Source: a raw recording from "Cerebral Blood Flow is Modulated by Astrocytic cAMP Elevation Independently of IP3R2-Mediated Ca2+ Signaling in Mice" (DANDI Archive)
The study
The authors ask whether raising cAMP in mouse cortical astrocytes, which wrap the brain's blood vessels, changes vessel diameter, and whether that needs calcium release through IP3R2. AAV delivers bPAC, an enzyme that makes cAMP under blue light, to astrocytes. The collection covers astrocyte cAMP, astrocyte calcium or labelled plasma, in awake or anaesthetised mice, with control and IP3R2-knockout comparisons.

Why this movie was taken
It is one of several cAMP-sensor recordings with light pulses. Female C57BL/6j mouse, 11 weeks, bPAC in astrocytes, ketamine-xylazine anaesthesia; somatosensory cortex from above, one-photon macroscope. Astrocytic Pink Flamindo (560 nm excitation) brightens as cAMP rises; vessels are dark; single cells are not resolved. Left: fluorescence, fixed contrast. Right: smoothed change from the first 18 s (mid-grey none, white brighter, black dimmer; range ±24.4%). Blue light is on from 18.9 to 19.9 s; the even flash then is light leaking into the camera. The clip runs 0 to 119.2 s, 150 frames 0.8 s apart, each averaging 4 raw frames (5 per s), cut from a longer recording. Motion and bleaching are uncorrected; blood volume, movement and bleaching also alter brightness. Scale not recorded; the view may be rotated or mirrored.

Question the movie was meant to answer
Does the astrocyte cAMP signal change after a 1 s blue-light pulse and, if so, when, where and for how long?

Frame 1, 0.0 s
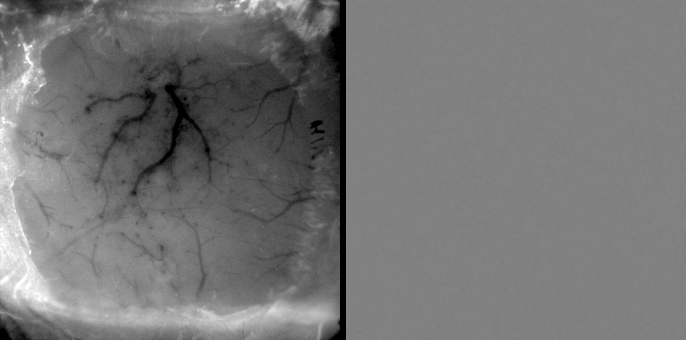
Cortical astrocytes tile the tissue beneath this window, each sending fine processes around synapses and endfeet onto arterioles, capillaries and venules. In these cells, cAMP is normally made by adenylyl cyclases downstream of receptors such as those for noradrenaline or adenosine, and removed by phosphodiesterases; it acts through PKA and Epac on metabolism and possibly on signals to vessel muscle. Here bPAC bypasses the receptors: blue light should make the astrocytes convert ATP to cAMP directly, and Pink Flamindo in the same cell type should report the rise as brighter fluorescence. The test is how quickly cAMP climbs, whether all the transduced cortex responds, and how long clearance takes.

Before the pulse, the astrocyte population is at rest under ketamine-xylazine, with cAMP near its basal level: the change map is almost uniformly mid-grey, without a patch or vessel-shaped deviation. Resting fluorescence comes diffusely from the whole parenchyma, a blend of many unresolved cells, while branching surface vessels stand out dark because haemoglobin absorbs light and blood carries no sensor. That absorption matters later, since a vessel that dilates would dim the signal locally without any fall in cAMP. The bright margin is probably the bone or cement edge, not responding astrocytes.

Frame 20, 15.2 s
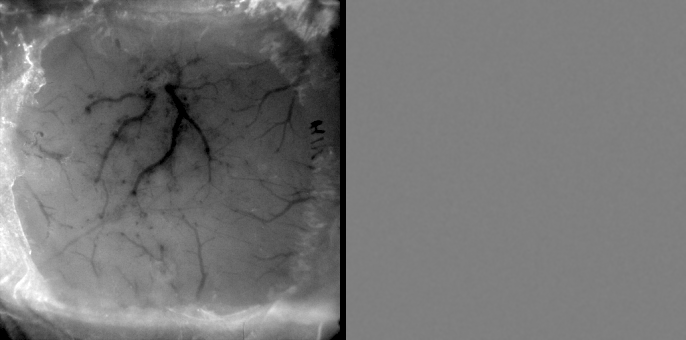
The astrocytes hold their cAMP steady through these 15 s: the change map stays mid-grey from edge to edge, with no patch, wave or vessel-shaped deviation beyond noise, and the surface vessels show no visible change in calibre. Steady cAMP does not mean idle enzymes, since basal cyclases and phosphodiesterases presumably keep turning it over at matched rates. Ketamine-xylazine probably helps keep the baseline quiet, because xylazine, an alpha-2 agonist, suppresses the noradrenaline release that can otherwise drive astrocyte receptors.

The stillness also says that the 560 nm imaging light is not progressively activating bPAC to a degree the sensor detects, and that bleaching and blood-volume drift are small on this scale. Because the map is referenced to this same period, it cannot reveal the absolute cAMP level, or a constant dark activity of bPAC already raising it. A sustained departure after the pulse would therefore stand out against a stable baseline.

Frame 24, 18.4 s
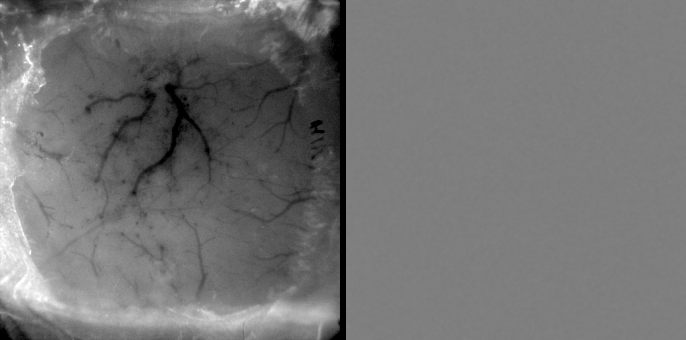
The astrocytes are still at their basal cAMP level just before the stimulus. Pink Flamindo shows no patch, gradient or vessel-shaped change above noise, and the pial vessels keep their visible calibre. The light-leak flash has not appeared, so there is no sign yet that bPAC has been driven.

This last stretch before the pulse shows no upward or downward trend, which makes it unlikely that a slow spontaneous rise, such as one from a surge of noradrenaline, is already under way and could be mistaken for a response. Small or single-cell fluctuations could still be hidden, because each point blends many astrocytes. In biochemical terms, synthesis and phosphodiesterase breakdown are probably still balanced. A pulse of bPAC activity should tip that balance toward synthesis, and the sensor would then brighten for as long as cAMP stays raised, outlasting the flash itself.

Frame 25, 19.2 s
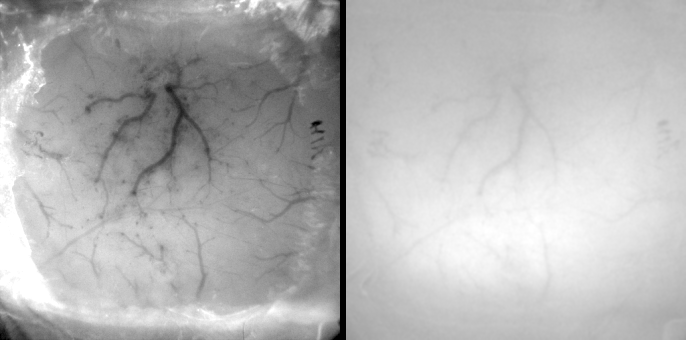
The astrocytes are now under blue light, so their bPAC is probably switching on: its flavin domain absorbs the light and releases the attached cyclase to turn ATP into cAMP. No cAMP rise can be read yet. The whole field jumps brighter within one frame, including the bone or cement margin, where no astrocytes should respond, as expected of leaked light.

The flash is not quite even. It is strongest over the cortex away from the main vessel trunk, which may mean a larger light dose there, so a later patch of cAMP in that place could partly reflect illumination. Vessels brighten less than the parenchyma and appear as a darker tree, probably because haemoglobin absorbs the added light; their calibre looks unchanged, so this is not dilation. In other work, bPAC stays active for seconds to tens of seconds after light ends, so cAMP synthesis could continue beyond this pulse.

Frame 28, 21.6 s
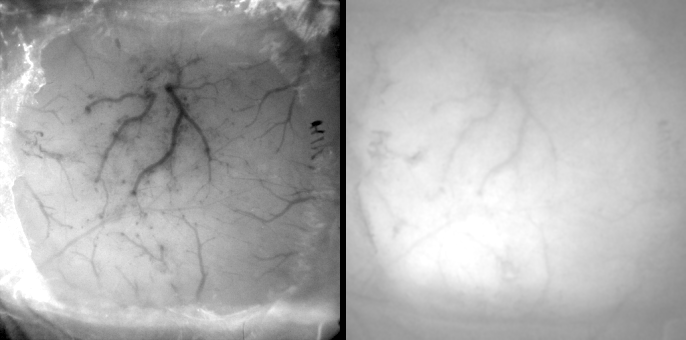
The astrocytes now probably hold raised cAMP: Pink Flamindo stays bright across the exposed cortex after the blue light ends. The brightness at 20.0 s still includes leaked light, so 20.8 s gives the first clean reading, with a rise of about 11% near the root of the main vessel tree and at least 22% beyond the vessel ends. From there to 21.6 s the signal creeps up slightly, with no wave spreading outward. That near-simultaneous onset fits bPAC making cAMP in many astrocytes at once, and the small further rise fits an enzyme still active in the dark. The surrounding margin drops as the leak ends but stays about 7 to 11% raised, perhaps from fluorescence scattered out of responding cortex.

The strongest increase lies beyond the vessel ends, overlapping the brightest part of the flash but shifted to one side. Light dose and uneven expression of bPAC or sensor could both contribute. Vessels stand out as weaker-signal lines, as expected of blood without sensor, and show no visible calibre change. Blue light can photoswitch related mApple sensors, but a control mouse given the same pulse was back at baseline by 21.6 s, so this is unlikely to explain the sustained rise.

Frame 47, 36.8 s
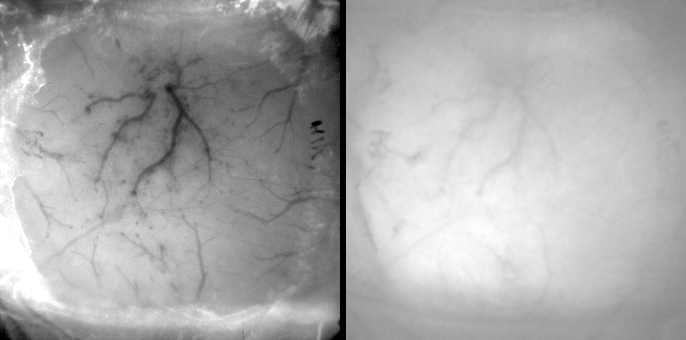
The astrocytes probably keep cAMP high well after the pulse and only begin to lose it in this interval. Pink Flamindo creeps up across most of the cortex to a maximum at about 24 to 28 s, holds a plateau to about 31 s, then starts to dim gently. At 36.8 s, about 17 s after the blue light ended, roughly nine-tenths of the rise remains everywhere. The patch beyond the vessel tree is still the strongest region, though its peak is clipped by the display, so its true course at the top is hidden.

The likely sequence is that bPAC goes on making cAMP for some seconds in the dark, then synthesis falls below breakdown by phosphodiesterases. A sensor near its ceiling would also give a flat top while cAMP was already falling. The decline happens in place, with no front moving outward, which favours clearance within each cell over spread between astrocytes. Bleaching alone is an unlikely cause, given the nearly flat baseline before the pulse. Slow recovery of a photoswitched sensor is also unlikely, since that state lasts about a second in the related sensor R-GECO1 (PMC3586699). Extra blood absorbing light could contribute, although the pial vessels show no clear widening.

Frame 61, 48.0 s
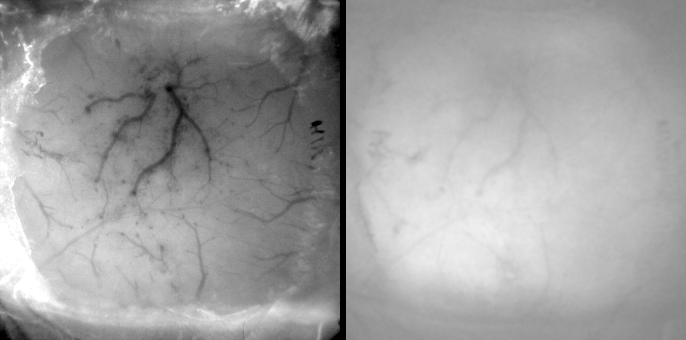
The astrocytes keep clearing cAMP, but much of the rise probably remains about 28 s after the blue light ended. Pink Flamindo dims smoothly across the cortex from 36.8 to 48.0 s, with no rebound or moving front. Cortex around the root of the main vessel tree is now nearer baseline, keeping about two-thirds of its maximum, while the region beyond the vessel ends keeps about four-fifths. The size of the rise alone does not set this order: the lateral cortex responded less than cortex on the other side of the vessel tree, yet keeps a larger share of its signal. Light dose, bPAC level or phosphodiesterase activity may therefore differ between regions, and background fluorescence makes the fractional change a poor guide to absolute cAMP.

The long tail probably reflects lingering bPAC synthesis opposed by phosphodiesterases, which PKA may boost as feedback. Since photoswitching of related mApple sensors usually reverses within seconds, it is a less likely cause of this tail. The pial vessels show no clear calibre change, though small dilations or added capillary blood could go unseen and contribute to the dimming.

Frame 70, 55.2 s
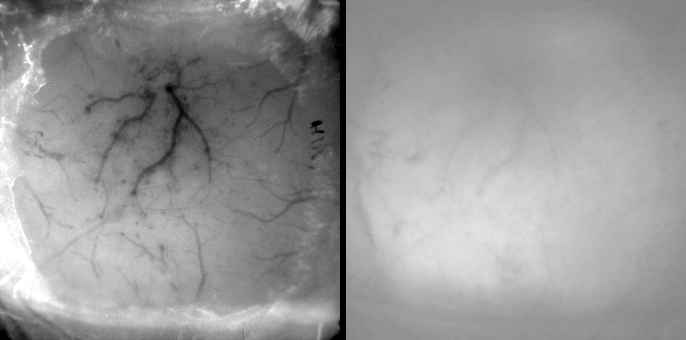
The astrocytes continue to lose cAMP, probably with breakdown increasingly dominating as bPAC settles into its dark state. Pink Flamindo dims steadily across the cortex from 48.0 to 55.2 s, faster than before and without a step or rebound. About 35 s after the light ended, cortex around the root of the main vessel tree has fallen to about half of its maximum, still some 6% above its pre-pulse level, while the region beyond the vessel ends keeps about three-quarters of its larger rise. If bPAC's active state lasts seconds to tens of seconds, as reported elsewhere, synthesis should be waning, and phosphodiesterases would increasingly set the pace.

The pial vessels now stand out less in the change map because the surrounding astrocyte signal is falling toward the little-changed vessel signal. Large dilation should instead leave darker or wider vessel lines, and none appear, so it is unlikely to explain the fading. A diffuse increase in capillary blood, or slow bleaching, could still make clearance look somewhat faster than it is.

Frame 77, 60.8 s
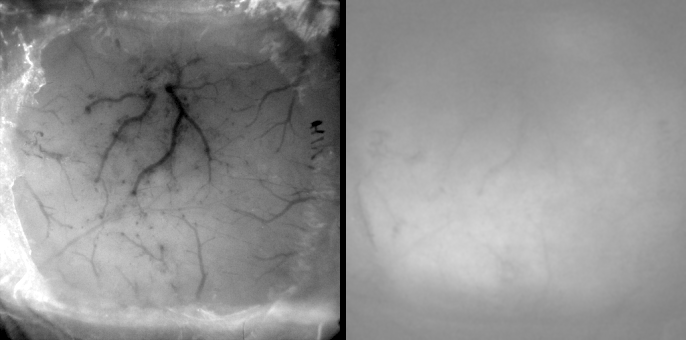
The astrocytes go on clearing cAMP, yet those beyond the ends of the main vessel tree probably still hold well above their resting level about 41 s after the blue light ended. Pink Flamindo fades gradually across the cortex from 55.2 to 60.8 s. Around the vessel root about a third of the rise remains, and the dimmer zone there now reaches further along the branches; beyond the vessel ends nearly two-thirds remains. No bright front travels, and each area fades in place, but the areas are not simply sinking together: root cortex is further through its own recovery, so its clearance began earlier or runs faster.

Phosphodiesterases probably now outpace whatever synthesis bPAC has left. Brightness need not track cAMP linearly: a sensor near saturation would hide early clearance, which might explain part of the plateau up to about 31 s and why loss beyond the vessel ends is still speeding up. Even so, a 1 s pulse has given these cells tens of seconds of probable cAMP exposure, long enough in principle to engage PKA. No clear change in pial vessel calibre accompanies it, though this view could miss small changes.

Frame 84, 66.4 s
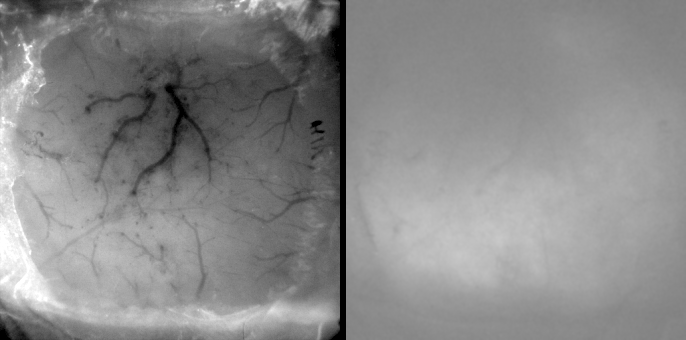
The astrocytes with the most remaining signal are now losing it fastest in absolute terms. From 60.8 to 66.4 s, Pink Flamindo beyond the vessel ends drops by nearly 3% of resting brightness, about twice as much as around the vessel root. As a share of what is left, though, the root loses more: about a third of its remainder, against roughly a sixth beyond the vessel ends. Loss simply proportional to the remaining signal would give equal shares, so the strongly raised region is being held back, perhaps by a sensor still close to its ceiling, by phosphodiesterases near saturation or by longer bPAC synthesis. Bleaching should lower the fractional signal by a similar amount everywhere, so this uneven fall argues against it as the main cause.

About 46 s after the light ended, cortex beyond the vessel ends still keeps about half of its rise, and its patchwork of brighter and weaker areas fades in place. The loss is smooth, with no rebound, so there is no sign of renewed cAMP synthesis. Pial vessels fade further into the change map without visible widening, although diffuse capillary filling could still add to the dimming.

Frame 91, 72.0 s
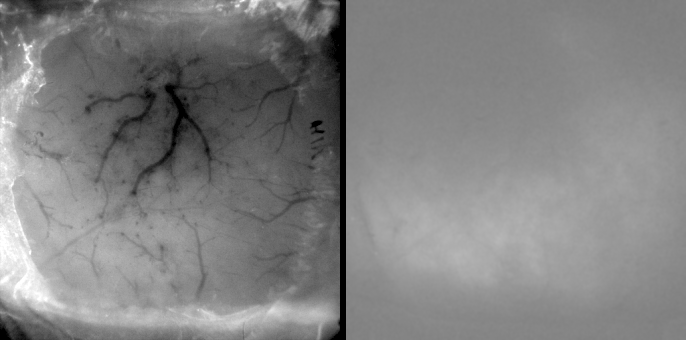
The astrocytes beyond the vessel ends are now going through their steepest loss of cAMP signal, though they still appear raised about 52 s after the blue light ended. From 66.4 to 72.0 s Pink Flamindo there falls by about 0.6% of resting brightness per second, leaving nearly two-fifths of its maximum, with no step, rebound or moving front. Cortex around the vessel root, with little left to lose, changes much less. An acceleration this late is not what simple exponential clearance read by a linear sensor would give; it fits cAMP falling through the sensor's working range after an earlier, partly hidden decline.

The remaining signal is mottled, with weaker gaps between brighter lobes that stay in place as they fade. Fixed patchiness suggests local differences in bPAC or sensor expression, or in overlying vessels, rather than cAMP moving between astrocytes.

The pace cannot be assigned to one enzyme: if phosphodiesterases act fast, cAMP would largely track the slow dark decay of bPAC instead. Slow unbinding of cAMP from the sensor is less likely to last this long. Pial vessels show no clear widening.

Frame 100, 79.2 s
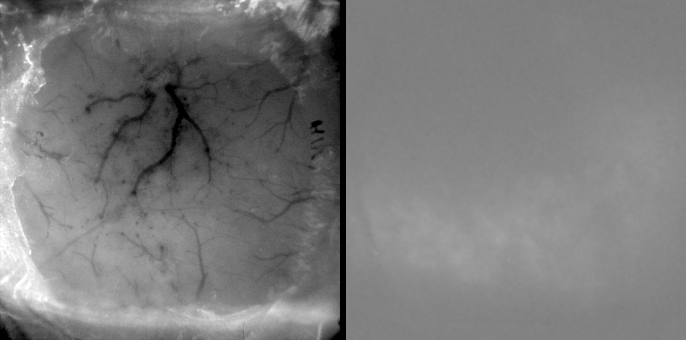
The astrocytes beyond the vessel ends have lost more cAMP but are probably still slightly above rest about 59 s after the blue light ended. From 72.0 to 79.2 s, Pink Flamindo fades gradually there, leaving a faint, mottled band that curves around the near-baseline cortex and keeps its brighter spots in place. With no rebound or spread, there is still no sign of renewed synthesis or of astrocytes passing the signal on.

Around the vessel root, the signal settles close to its pre-pulse level without a clear undershoot. Strong overcorrection by phosphodiesterases is therefore not evident, nor is a large loss of light to bleaching or added blood, although a small residual cAMP rise could mask either. The pial vessels keep their visible calibre. A return of cAMP toward rest need not end its effects: proteins phosphorylated by PKA, if it was engaged, could stay modified until phosphatases act, which this sensor cannot show.

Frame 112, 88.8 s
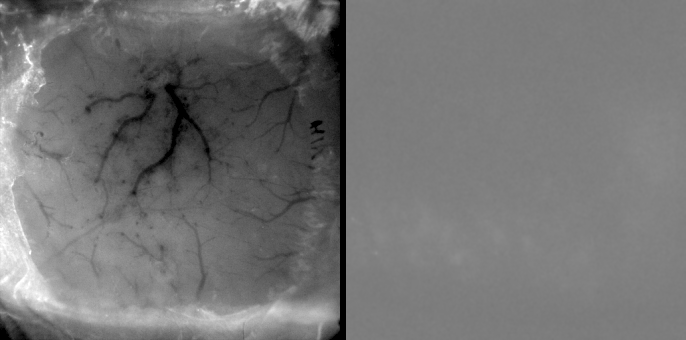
The astrocytes have probably cleared most of the light-evoked cAMP by about 69 s after the pulse. From 79.2 to 88.8 s, the Pink Flamindo band beyond the vessel ends fades smoothly into the surrounding cortex, leaving a few faint foci and a weak patch near the lateral edge. The foci were already among the brightest spots and dim without moving, so they are probably sites of strong bPAC or sensor expression finishing their decay, not new release; whether each is one cell or a cluster cannot be resolved.

Such a nearly complete return suggests that bPAC has largely switched off and phosphodiesterases again balance basal synthesis. It also argues against lasting photoconversion of the sensor. Cortex around the vessel root also seems to dim very slightly, so a little bleaching or added blood could be hiding residual cAMP and make recovery look earlier than it is. The pial vessels still show no clear calibre change.

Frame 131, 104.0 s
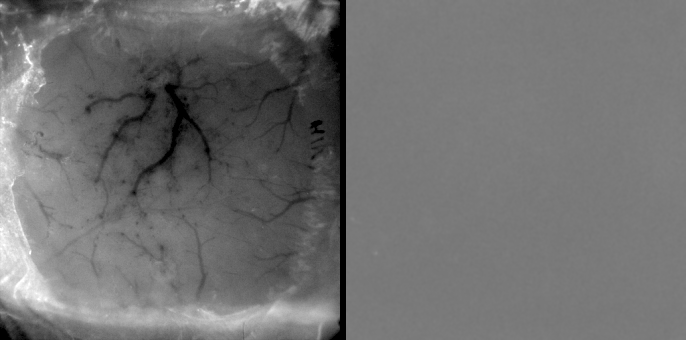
The astrocytes have probably returned close to resting cAMP by about 84 s after the pulse. Pink Flamindo's faint band beyond the vessel ends fades in place, its last foci sink into the background by about 99 to 102 s, and the weak patch near the lateral edge fades at about the same time or slightly later, leaving no clear cortical pattern. That lateral cortex had risen only about half as much as the cortex beyond the vessel ends, so the last sites to recover were not simply the most strongly responding ones. With no rebound or outward spread, each region probably cleared its own cAMP as bPAC switched off and phosphodiesterases degraded what remained.

The whole map now sits about 1% below its pre-pulse grey, and the margin shares this shift. A broad dimming that includes tissue without an obvious response fits bleaching or illumination drift better than astrocytes pushing cAMP below rest; a control mouse without a sustained response dimmed by nearly 2% over the same time. It could hide a small, widespread residual rise, so the disappearance of the regional pattern is firmer evidence of recovery than the absolute brightness. The pial vessels still show no clear calibre change.

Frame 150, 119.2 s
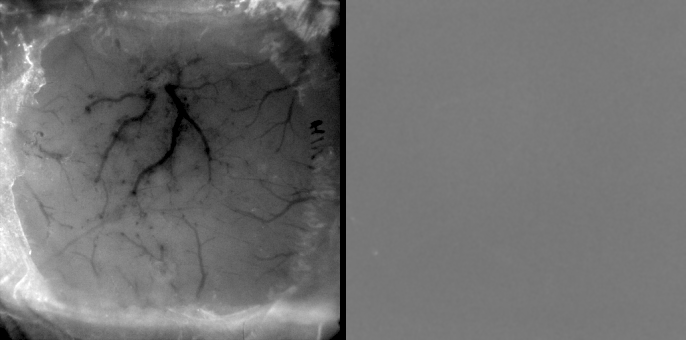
The astrocytes show no further cAMP response and have probably settled near rest: from 104.0 to 119.2 s, Pink Flamindo shows no patch, rebound or spreading signal. The overall dimming deepens only slightly, from about 1.0% to 1.3%, and is a little greater beyond the vessel ends than at the vessel root; bleaching in proportion to sensor content could do this, though a small undershoot or added blood is not excluded. Faint points at the bright window margin have grown slowly since well before this, while the cortex was fading, so they more likely reflect slight movement or a local optical change than cAMP held in astrocytes.

The quiet finish suggests that one pulse left no self-sustaining cAMP production, with basal synthesis and phosphodiesterase breakdown probably matched again. Taken together, the signal had risen by about a second after light-off, was strongest beyond the vessel ends, held to about 31 s and then faded over roughly 70 s. A control mouse given the same pulse showed only the flash, which makes a lasting blue-light effect on the sensor unlikely. The pial vessels keep their visible calibre, but this view cannot rule out small diameter changes, and calcium was not measured.

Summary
Mouse cortical astrocytes expressing bPAC should make cAMP under blue light, while phosphodiesterases degrade it; Pink Flamindo reports the balance across unresolved cells. From 0 to 18.4 s the signal was nearly flat, consistent with stable basal cAMP under anaesthesia. Leaked light masked the pulse at 19.2 s and part of the signal at 20.0 s. By 20.8 s, about 1 s after light-off, the sensor was brighter across the exposed cortex, from about 11% near the root of the main vessel tree to at least 22% beyond the vessel ends. It crept up to a maximum at about 24 to 28 s, held to about 31 s, then faded in place without a wave or rebound. Cortex around the vessel root was at half of its maximum at about 54 s and near baseline by about 72 to 79 s; cortex beyond the vessel ends reached half at about 67 s and was still raised, by about 4%, at 79.2 s. The regional pattern had gone by about 99 to 104 s, leaving a slight dimming of 1 to 2% to 119.2 s, as expected of bleaching or drift. Declining bPAC activity and phosphodiesterase breakdown probably produced this recovery together. Pial vessels showed no clear calibre change, though small changes could be missed.

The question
Yes: the astrocyte sensor signal rises after the pulse. The rise is clean of leaked light by 20.8 s, near maximal to about 31 s, and spans the exposed cortex, strongest beyond the vessel ends. Averaged over the cortex it halves at about 62 s; it is reduced to a band at 79.2 s and gone as a regional pattern by about 99 to 104 s, roughly 80 s after light-off. The movie answers when, where and how long clearly for fluorescence, but only partly for cAMP. Leaked light hides onset, display clipping hides the top of the strongest region, sensor saturation may flatten the plateau, and slow dimming blurs the endpoint. In a control mouse the same pulse gave only the flash, back to baseline by 21.6 s, so a lasting blue-light effect on the sensor is unlikely; sensor-only cells likewise showed little increase under blue light (PMC5544736). This movie shows one pulse, but a second 1 s recording from the same mouse repeated the pattern and timing.

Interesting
1. The decline accelerates for tens of seconds instead of slowing: beyond the vessel ends it is steepest at about 72 s. A 200 ms pulse in the same mouse gave a nearly as large peak but halved about 20 s earlier. A sensor close to its ceiling, with cAMP already falling beneath it, would explain both; saturated phosphodiesterases or prolonged bPAC activity could contribute. Confidence is moderate. A graded series of pulse lengths, a lower-affinity sensor and phosphodiesterase inhibition would separate these.

2. Recovery time differs by region but does not simply follow the size of the rise. Lateral cortex rose less than cortex on the other side of the vessel tree (about 15% against 18%), yet halved about 11 s later. Greater light dose or bPAC level hidden by background fluorescence, or slower local breakdown, are possible; I favour the former, with low confidence. Illumination and expression maps with a calibrated sensor would test this.

3. Late signal broke into fixed lobes and foci (72.0 to 88.8 s), and the same pattern returned in the other recordings from this mouse. It is therefore a stable feature of the tissue: patchy bPAC or sensor expression is likely, but clusters of astrocytes with distinct cAMP handling are possible; confidence is moderate. Two-photon imaging and staining of the same sites would test this.

4. The margin stayed 7 to 11% raised after the flash and faded on the timetable of the cortex beside it, early next to the vessel root and later next to the cortex beyond the vessel ends. Scattered fluorescence from responding astrocytes, including those under bone, is probable; confidence is moderate. Confined illumination would test this.

